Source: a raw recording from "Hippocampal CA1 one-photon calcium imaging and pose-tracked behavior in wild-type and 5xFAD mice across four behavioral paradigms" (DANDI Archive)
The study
A collection of miniscope recordings from freely moving mice in open fields (plain, patterned floor, objects) and a contextual fear task, made for asking how CA1 cells represent place, movement, objects and context. Some experiments add 5xFAD mice or MK-801; this mouse is wild type, with no drug listed.

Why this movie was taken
One recording of many, not chosen for what it shows. A 7-month-old female explores a round 98 cm arena with a plain floor, first of two sessions. Dorsal CA1 is seen through a GRIN lens; GCaMP6s (viral, CAG promoter) brightens as calcium rises in active neurons. Left: fluorescence, fixed contrast. Right: local rise above each pixel's 30th percentile, diffuse background removed, black 0 to white +12.5%; field-wide changes show only on the left. Pixels 2.53 µm; 178 frames over 59.43 s, each averaging 10 raw frames (about 0.34 s), motion-corrected; lossy compression leaves blocky texture. The clip starts 411 s into the session. Speed is 3-9 cm/s until 10 s, then 1-2 except 26-28 s (7) and 30-32 s (10). Auto-scored rearing: 6.8-7.9, 10.4-17.0, 18.2-25.0 s. By the wall 0-4.4 and 5.7-9.2 s; centre 4.4-5.7 s and from 9.2 s. No stimulus is given.

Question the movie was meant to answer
Which places in the field change in brightness, when, and does this vary with the mouse's movement, rearing or position?

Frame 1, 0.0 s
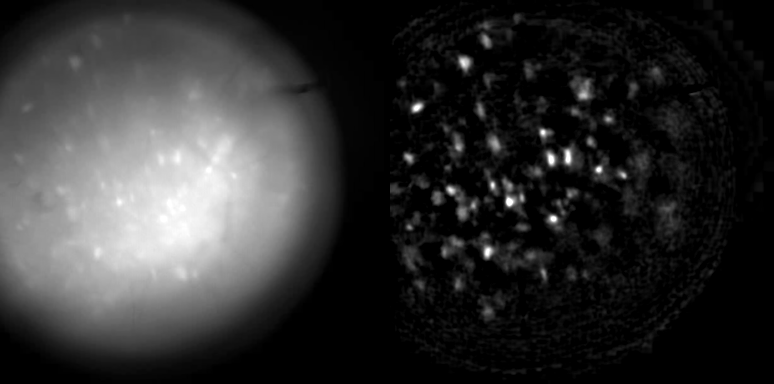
Dorsal CA1 lies beneath the lens: a sheet of pyramidal cells with interneurons among and around it, all potentially labelled because the CAG promoter does not select one cell type. When a cell fires a burst, calcium enters through voltage-gated channels and binds GCaMP6s, which brightens within a few hundred milliseconds and fades over a second or more, so each flash is a smeared record of spiking. In other work, many pyramidal cells fire only in particular places, and running brings theta rhythm while pauses favour brief synchronous replay. This recording asks whether such cells switch on and off as this mouse walks, rears, stops and leaves the wall.

The mouse is now moving beside the wall, and a sparse, scattered subset of CA1 cells is in a raised-calcium state. A few dozen compact, soma-sized spots stand above their own low baseline, strongest in a pair of neighbouring cells near mid-field and several cells below and beside them, while most tissue between is quiet. Broader, fainter patches are probably out-of-focus cells or neuropil. The central glow in raw fluorescence mixes resting GCaMP signal with scattered light, so it does not measure firing. One frame cannot tell rising calcium from decaying calcium, nor link any cell to place.

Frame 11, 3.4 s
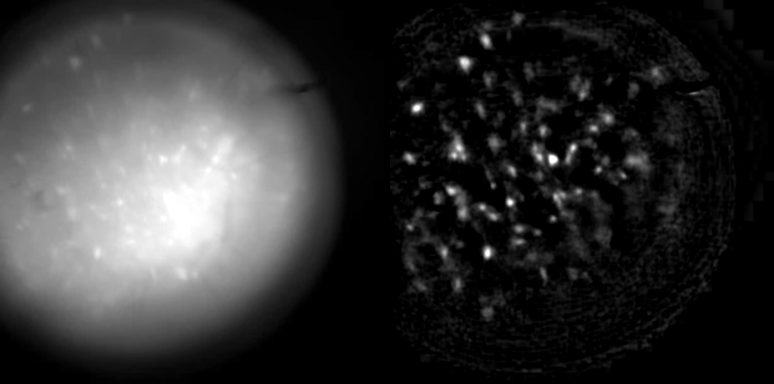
CA1 is changing which cells are active while the mouse keeps moving along the wall, with no collective on or off switch. The cell below and beside the mid-field pair dims steadily over the whole interval, as expected when bursting stops and calcium is pumped out while GCaMP6s slowly releases it. In the pair, the left cell stays bright and is strong again at the end, whereas the right one fades as an adjoining spot lights up, probably an overlapping neighbour. Several fainter cells around the pair also rise.

Cells toward the upper left and lower centre of the field hold their signal for more than three seconds, which suggests repeated firing rather than one decaying transient. The raw central glow strengthens late, between 2.7 and 3.4 s, probably from summed neuropil and out-of-focus cells, though a slight focus or blood-flow change could do the same. The turnover fits place-tuned firing, but one pass cannot show it.

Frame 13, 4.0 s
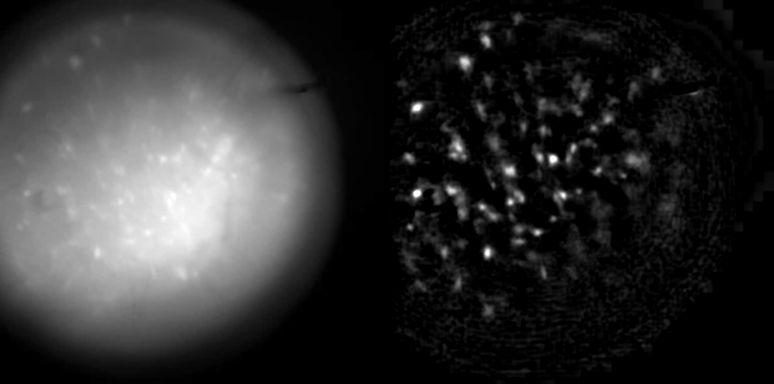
Individual CA1 cells are joining the active set while the shared background signal subsides, so the two are moving independently. One cell near the left edge of the imaged field, at baseline at 3.4 s, appears at 3.7 s and is among the brightest by 4.0 s. That climb fits a fresh burst, with calcium entering faster than GCaMP6s can release it. A cell left of and just below the mid-field pair also brightens steadily, as do smaller ones below it, while the cell beneath it dims. Several strong cells, including the upper-left and lower-centre ones, stay bright, probably through continued firing.

The raw central glow falls through both steps, as do faint patches in the lower right, making the earlier rise a brief swell. Synchronous input to neuropil could produce that, but so could focus or blood flow. The mouse is still by the wall, so the new cells cannot yet be tied to leaving it.

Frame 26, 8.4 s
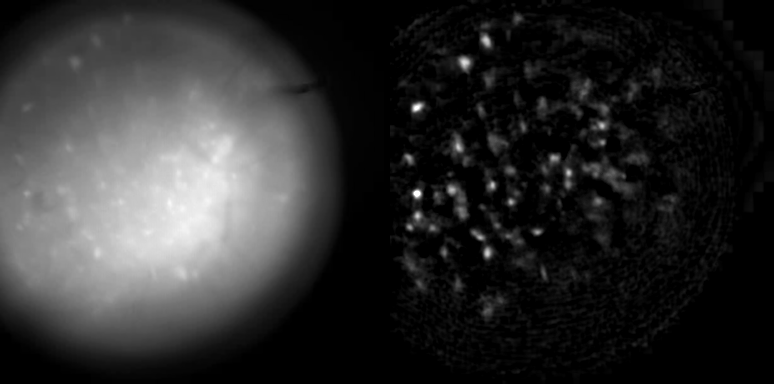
CA1's active set is turning over cell by cell as the mouse briefly leaves the wall, returns and rears. The left cell of the mid-field pair stays strong to 6.0 s, then fades. The cell left of and just below it peaks near 4.7 s and is largely gone by 7.1 s, a gradual decline consistent with firing that slows or stops while calcium is cleared. A cell below that one peaks at 6.0 s, and a small one farther left flashes around then and is gone by 7.7 s.

Two spots just right of the pair emerge by 7.7 s, along with a broad patch beyond them, probably neuropil or blurred cells. This follows the onset of rearing, but the mouse's position also changed, so neither cause is separable.

The bright left-edge cells hold for the whole interval. For the newly lit one, this favours sustained firing over the single burst suggested earlier. The raw glow is weaker by 8.4 s, without a matching loss of these cells.

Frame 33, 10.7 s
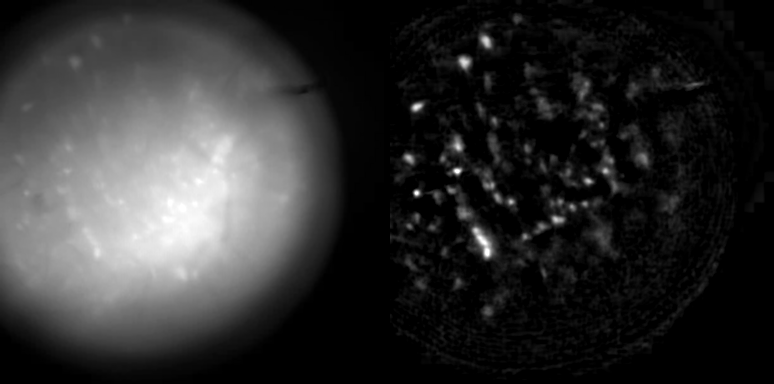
CA1 recruits a linked strip of tissue as the mouse moves into the centre, while cells lit during the previous rear drop out. In the lower left, a short rod and the round cell beside it, separate until 9.4 s, are joined by 10.1 s, and the bridge between them keeps brightening to 10.7 s. The joined streak is roughly 70 µm long, too long for one soma, so it is probably a dendrite filling with calcium or adjacent cells firing together. A beaded chain extends at lower centre from 10.4 s, probably through similar recruitment. The streak precedes the scored rear at 10.4 s, so rearing onset did not start it, although approach or preparation could contribute.

The two spots right of the mid-field pair fade by 10.1 s, and a small left-side cell flares at 10.7 s. As the rear begins, a dark vessel near the lens margin shifts by about 2 µm, so movement may add to the last step of brightening. It cannot explain the streak's start, because the streak was already climbing from 9.7 s while the vessel held still.

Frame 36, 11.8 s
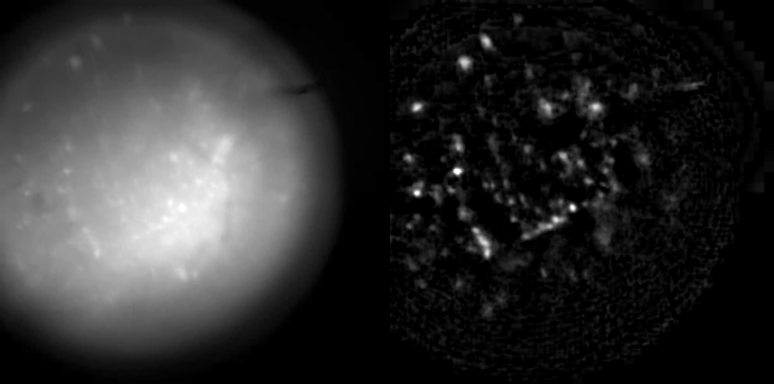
CA1's activity moves from one elongated structure to another while the mouse stays reared in the centre. Beneath these separate changes the whole field starts to darken: raw fluorescence falls about 6% everywhere from 10.7 to 11.8 s, just after the rear begins, so a signal shared across the tissue is dropping. It could be summed neuropil calcium, blood or a posture-linked optical change. The lower-left streak dims too, as calcium clears faster than it enters. The lower-centre beads meanwhile fill into a nearly continuous line, and a compact cell at its upper-right end rises sharply by 11.4 s, also visible in raw fluorescence.

This line may be a horizontally running process. In other work, oriens interneurons and pyramidal basal dendrites can extend this way, and CAG could label both. The end cell need not be its soma: it peaks well after the beads appeared, whereas a back-propagating spike crosses a dendrite in milliseconds. A row of separate cells remains possible.

Above mid-field, two broader cells brighten in turn, the left by 11.1 s and the right by 11.4 s. Their recruitment during the rear does not show rearing tuning. The upper-left cells hold nearly steady.

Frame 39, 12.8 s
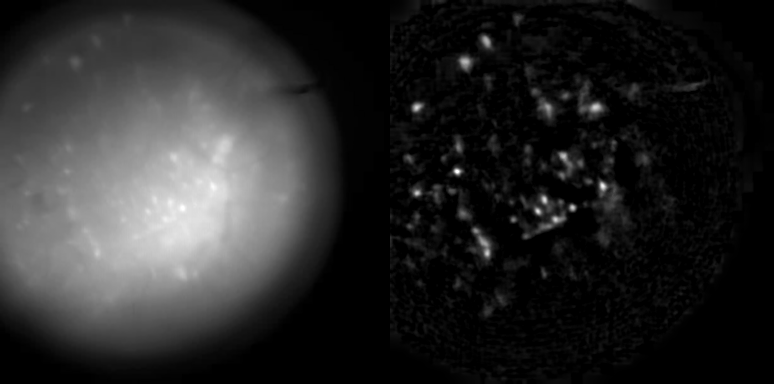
CA1 recruits four cells in stages while the mouse holds its rear in the centre. One just above the lower-centre line and one in mid-field light together by 12.1 s and stay lit. A third, toward the right of mid-field, appears faintly by 12.1-12.4 s and is strong at 12.8 s, when a fourth lights just above the first. Each rise fits a fresh burst loading GCaMP6s. Because they stagger over about 0.7 s, one brief synchronous replay event is unlikely to explain all four, though each frame blurs 0.34 s. They start nearly 2 s after rearing began, so rear onset is not an immediate trigger; posture, place or internal sequencing could be.

The line dims slightly as the new cells rise, so these cells are probably separate neurons, not parts of that process. The lower-left streak and a left-edge cell also decline, while the upper-left cells persist. Raw fluorescence falls a further 7% across the whole field, so a shared background swell did not produce the new cells.

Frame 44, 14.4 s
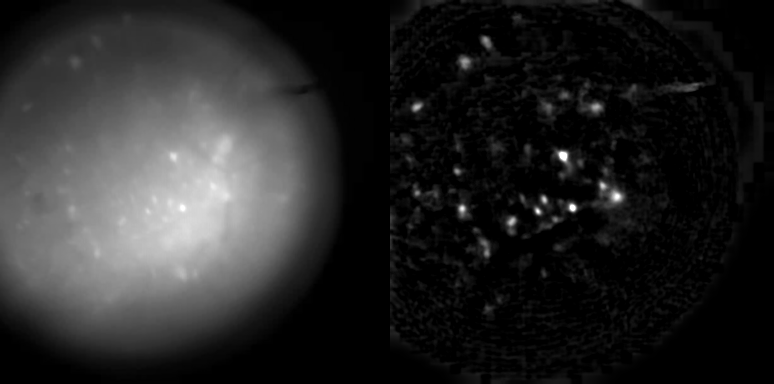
CA1 recruits several scattered cells within about 0.7 s while the mouse stays reared in the centre. The cell at the lower-centre line's upper-right end climbs by 13.1 s and stays strong. A left-side cell and one beyond the line's lower-left end light by 13.4 s, just as the mid-field cell recruited earlier surges again. The right-of-mid-field cell then fades as its lower-right neighbour emerges from a diffuse patch, peaking near 14.1 s. This clustering could reflect shared input or a synchronous burst, but spike timing is unresolved. At 1-2 cm/s the mouse barely travels, so a new place is an unlikely cause; head direction or internal state could contribute.

The line keeps dimming as its end cell brightens, strengthening the case that they are separate. The mid-field cell stays bright to 14.4 s, through continued firing or slow GCaMP6s decay, with clipping hiding its true peak. The lower-left streak and the broad cells above mid-field fade. Raw fluorescence keeps falling across the whole field, by another 6%, so these cells brighten against the shared trend.

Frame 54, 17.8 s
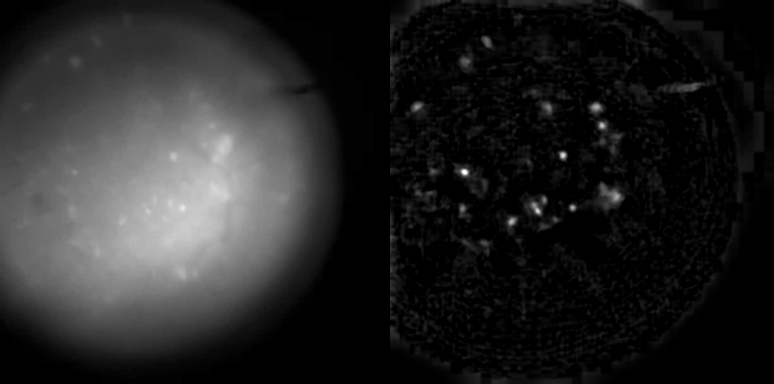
CA1 swaps a few members of its active set in a staggered sequence while the mouse stays almost in place, on top of a slow field-wide darkening. Raw fluorescence has fallen about 22% since the rear began and levels off near 17 s; the end of the rear at 17.0 s brings neither recovery nor an abrupt change in cells. The cell beyond the lower-centre line's lower-left end peaks near 15.1-15.4 s, then declines. A compact cell lights above and right of mid-field by 15.4 s, with a fainter patch below it. A left-side cell, absent at 15.4 s, is among the brightest by 16.1 s, beside the faint spot seen there before, so it is probably a neighbour. Both newcomers remain lit at 17.8 s. Each fits a fresh burst, and since they began during the rear, coming down did not trigger them.

The mid-field cell and the line's end cell dim gradually over some 2-3 s, even relative to the tissue around them, probably as firing slows and calcium clears. The long-steady upper-left cells look fainter too, but the brighter one still stands about 40% above its surroundings, as before. Its apparent fade therefore mostly follows the shared darkening and need not mean that it fired less.

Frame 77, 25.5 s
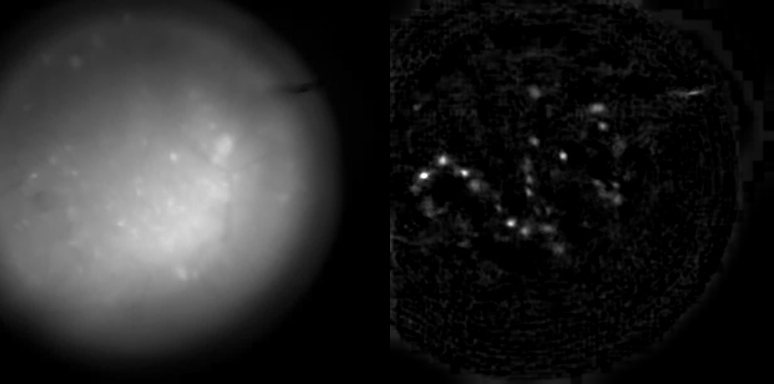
CA1 replaces most of its active set during this second rear, and some cells switch off and then on again while the mouse barely travels. The compact cell above and right of mid-field dims until about 21.5 s, then rebounds by 22.8 s. The left-side cell follows a similar course, and the two cells toward the upper right fade and partly return by 24.2 s. Renewed calcium entry would explain these rebounds, since decay runs only downward. Changes in head direction, posture or internal sequence are likelier drivers than a new place.

A far-left cell, faint at 21.5 s, becomes the brightest by 22.8 s, also in raw fluorescence, probably through strong bursting; as it weakens, a neighbour lights by 25.5 s. The mid-field group and right-hand patch decline, while lower-centre cells and a beaded column rise around 24.2 s.

Field-wide fluorescence stays flat at its low level until 25.2 s, so shared brightness does not drive these exchanges. The upper-left cells and long-lasting left-edge cell weaken, now relative to their surroundings as well: the brightest drops from about 40% above them to under 30%. That points to falling calcium in these cells, although it still glows visibly in raw fluorescence.

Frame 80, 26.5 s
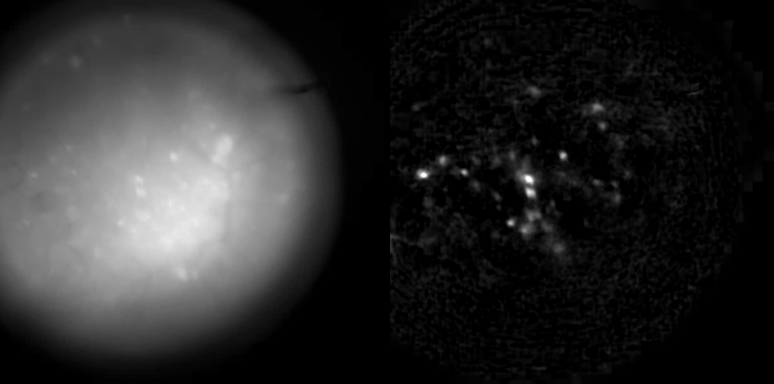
CA1 shifts its strongest activity from the far-left cells to a central column as the mouse ends its rear and sets off, while fluorescence recovers across the whole field. Raw brightness, flat throughout the second rear, rises about 9% between 25.5 and 26.5 s in every part of the field, so the change is shared rather than confined to the column. Summed neuropil calcium with walking would fit. The recovery also follows rear end, when a vessel near the lens margin snaps back by about 3 µm, so posture or focus could contribute. In other work on mouse cortex, a calcium-insensitive fluorophore rose only about 1% at locomotion onset [PMC12119086], which makes blood alone an unlikely cause.

The column's lower bead climbs first, clearly by 26.2 s; the upper one surges only by 26.5 s, when both are distinct in raw fluorescence. Each rise fits fresh bursts loading GCaMP6s. The staggered order suggests two neighbouring cells rather than one dendrite filled by a single back-propagating spike, though local dendritic events remain possible.

The far-left cell stays bright while its two neighbours to the right dim, consistent with slower firing and calcium clearance. The lower bead was already lit before the faster walking that starts near 26 s, so locomotion did not initiate it, though it may have boosted both.

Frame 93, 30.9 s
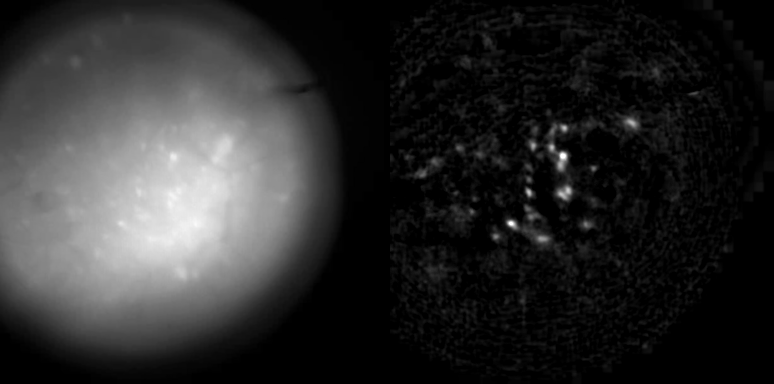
CA1's active set turns over through a walk, a pause and the start of a faster walk. The central column's two cells part ways. The upper one stays saturated to about 27.9 s, for nearly the whole walk, then fades over roughly 3 s, mostly during the pause, as expected if its firing stops when the mouse does and calcium then clears. The lower one is already dimming by 27.2 s, while the mouse still walks, and brightens again by 30.6 s as the faster walk begins. Two-second speed averages are too coarse to tie either cell to walking. The far-left cell also sinks nearly to baseline.

New cells join in a stagger: one right of the column by 27.2 s, one above it and another to the lower right by 28.9 s, and one farther above and right by 29.5 s. The last three arrive mainly during the pause, too spread out for one brief replay event.

The compact lower-centre cell drops out and returns by 29.5 s, before the faster walk. By 30.9 s the cell right of the column and the long-lived one above mid-field surge, the latter also in raw fluorescence. Their renewed bursting coincides with acceleration, so speed or a new place could drive it. One pass cannot separate these causes.

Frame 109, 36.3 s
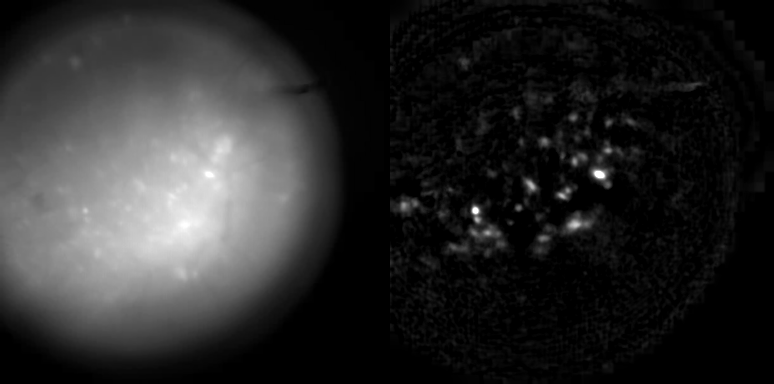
CA1 swaps its active set as the mouse finishes its faster walk, and the newcomers then hold while it barely moves. A compact left-side cell, at baseline at 31.9 s, is bright by 32.6 s with a fainter spot below it. A cell on the right, faint at 32.6 s, is strong by 33.6 s and climbs further. Both persist to 36.3 s and are distinct in raw fluorescence; the right cell's rise well after the walk ended points to continued firing rather than slow decay alone. Tuning to the place just reached would fit, but so would a pause-related state.

The cell above mid-field fades during and after the walk. The cell right of the column, now resolved as abutting spots, stays strong until about 34.9 s and then declines, so fast walking was not needed to keep it lit. The beaded line vanishes by 33.6 s, consistent with decay.

By 36.3 s a lower-left cluster and a far-left patch light up and a lower-right patch strengthens, while raw glow weakens.

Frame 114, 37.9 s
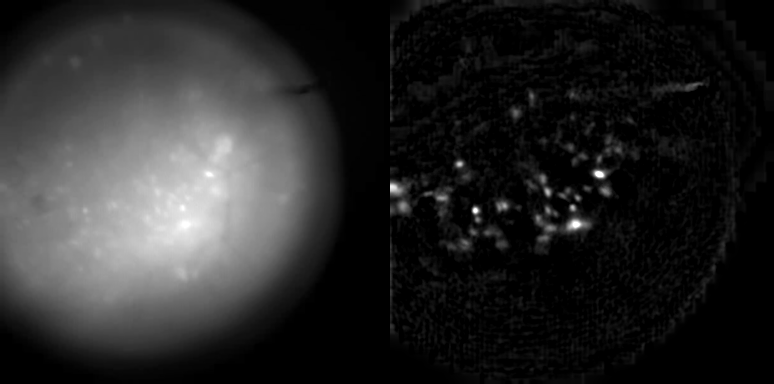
CA1 recruits more scattered cells while the mouse barely moves, so neither walking nor arrival at a new place readily explains these additions; a pause-related state, head turning or internal sequencing could. The lower-right patch strengthens by 36.6 s into a bright, soma-like core that holds to 37.9 s, favouring repeated firing in at least one cell. A cell high in the field flares at 36.6-36.9 s and then dims. Small cells just above the lower-right core emerge from 36.9 s, and another lights right of the persistent left-side cell by 37.3 s.

At the far left, the patch brightens and then fades as a neighbour at the field's edge rises from 37.6 s; a compact cell above the left-side cell appears only at 37.9 s. This spread over more than a second does not fit one brief replay event.

The tissue stays in one position from before 36.3 s to 37.9 s, judged by the vessel near the lens margin, so no new shift accompanies these onsets. Background haze does fall about 4%, which would make small spots look crisper without changing how much the cells fire. The left-side and right-hand cells persist.

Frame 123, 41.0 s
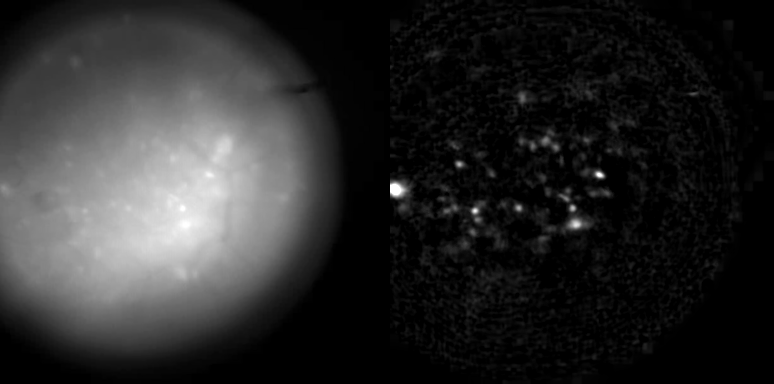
CA1 narrows its activity to a few persistent cells while the mouse stays nearly still, and a new group joins above mid-field. The cell at the far-left edge climbs until about 39.3 s and then holds, clear in raw fluorescence, as its lower-right neighbour fades. Nearly two seconds without decay favours continued firing.

The compact cell above the left-side cell peaks near 38.3-38.9 s, as an oblique streak lights beside it. The streak fades sooner, by about 39.6 s. It could be a dendrite, since thin processes clear calcium faster than somata, or a separate cell.

Several small spots above mid-field emerge by 38.9 s, are strongest around 39.6-40.3 s and then weaken, perhaps through shared input. Many spots around the lower-right core fade, while the core itself dims only slightly.

Between 37.9 and 38.6 s the vessel near the lens margin shifts by about 3 µm, and raw detail softens. This small tissue movement may explain some losses and some of the new spots, but not the edge cell's continued rise afterwards.

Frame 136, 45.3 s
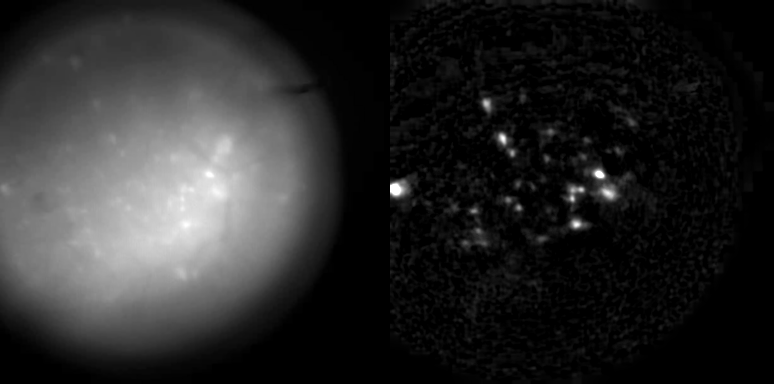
CA1 adds new cells in stages while the mouse barely moves, as several left-side cells and the group above mid-field fade. A touching pair above and left of mid-field, silent at 43.0 s, is bright by 43.6 s, consistent with a strong burst. The lower, smaller spot leads slightly and then dims more clearly than its partner. It could be a thin dendrite clearing calcium faster than its soma, or a neighbour that fired and stopped sooner. A cell farther up, roughly in line with them, is faint at 44.0 s and strong by 45.0 s. That lag of over a second favours separate recruitment over one process filled by a single back-propagating spike.

The right-hand cell strengthens again by 43.0 s, probably through renewed bursting. A compact cell to its lower left peaks around 42.3-43.0 s and declines, while a broader cell or patch to its lower right rises from 44.7 s, also in raw fluorescence. The far-left edge cell and lower-right core dip and then brighten again at 43.6 s, as renewed bursts would do. Place change is an unlikely driver; head direction or internal sequencing remains possible.

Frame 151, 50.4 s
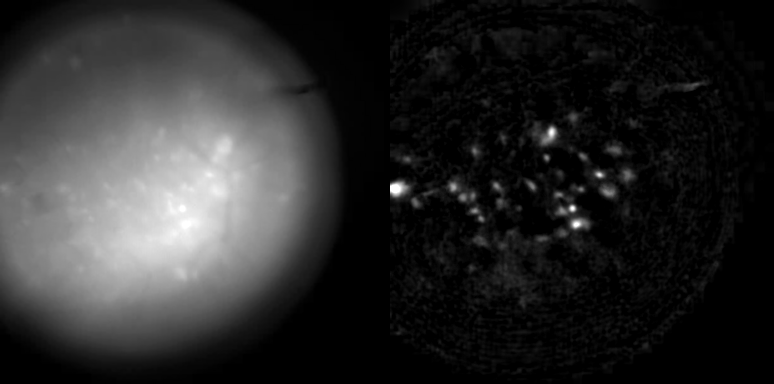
CA1 lets one group of cells run down while recruiting others, though the mouse barely moves. The touching pair above and left of mid-field and the cell farther up dim together over some 5 s, nearly vanishing by 50.4 s. That is slow for one GCaMP6s transient, so firing probably tapers off, or calcium buffering prolongs the decay. The right-hand cell also declines gradually, while the lower-right core strengthens by 47.7 s and remains bright, suggesting continued bursting. The far-left edge cell sags steadily until 49.7 s and then jumps back at 50.4 s, so it is bursting repeatedly rather than stuck at one level.

Just above the core, a small cell emerges by 48.0 s and is distinct in raw fluorescence by 50.4 s. Above mid-field, a cell surges between 49.7 and 50.4 s beside an earlier faint patch, also visible in raw fluorescence, consistent with a fresh burst.

A left-side cluster gains members over the same step. Shared input or a brief synchronous event could contribute, but the tissue also shifts by 1-2 µm at 50.0-50.4 s and raw detail sharpens, so movement may have unveiled some of these spots. It would not readily explain the gradual exchange beforehand.

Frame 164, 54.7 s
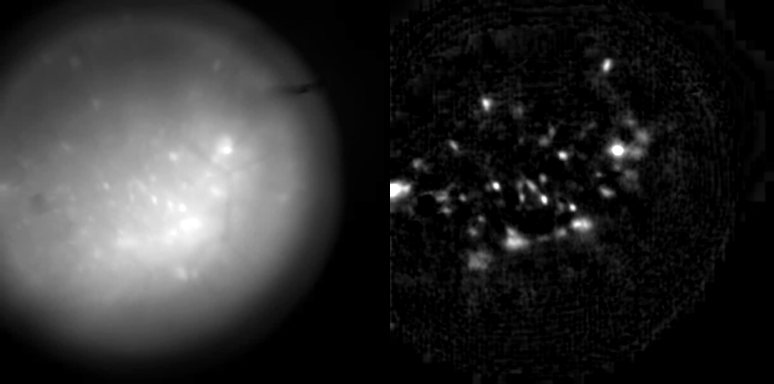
CA1 first recruits cells one by one, then lights a scattered group almost together while the mouse barely moves. A compact cell left of mid-field jumps by 50.7 s, as in a strong burst, and dims slowly after 52.4 s. A broad lower-centre patch builds more gradually to 52.7 s and holds, probably blurred cells or neuropil under sustained input. The cell toward the upper right climbs in steps and saturates by 53.4 s, favouring continued bursting, while the cell above mid-field runs down.

Between 54.1 and 54.7 s, a cell high in the field, several mid-field spots and a lower-left patch rise, and one toward the upper left, faint since 53.4 s, surges. Ten of 115 tracked sites step up in a single 0.34 s interval, more than at any earlier moment here and more than independently timed cells would be expected to produce. The tissue moves by less than 1 µm meanwhile, so movement is unlikely to create rises this large. This is the clip's best candidate so far for a shared input or brief synchronous event. In other work, ripple-associated replay during pauses does this, but spike timing and field potentials are missing here.

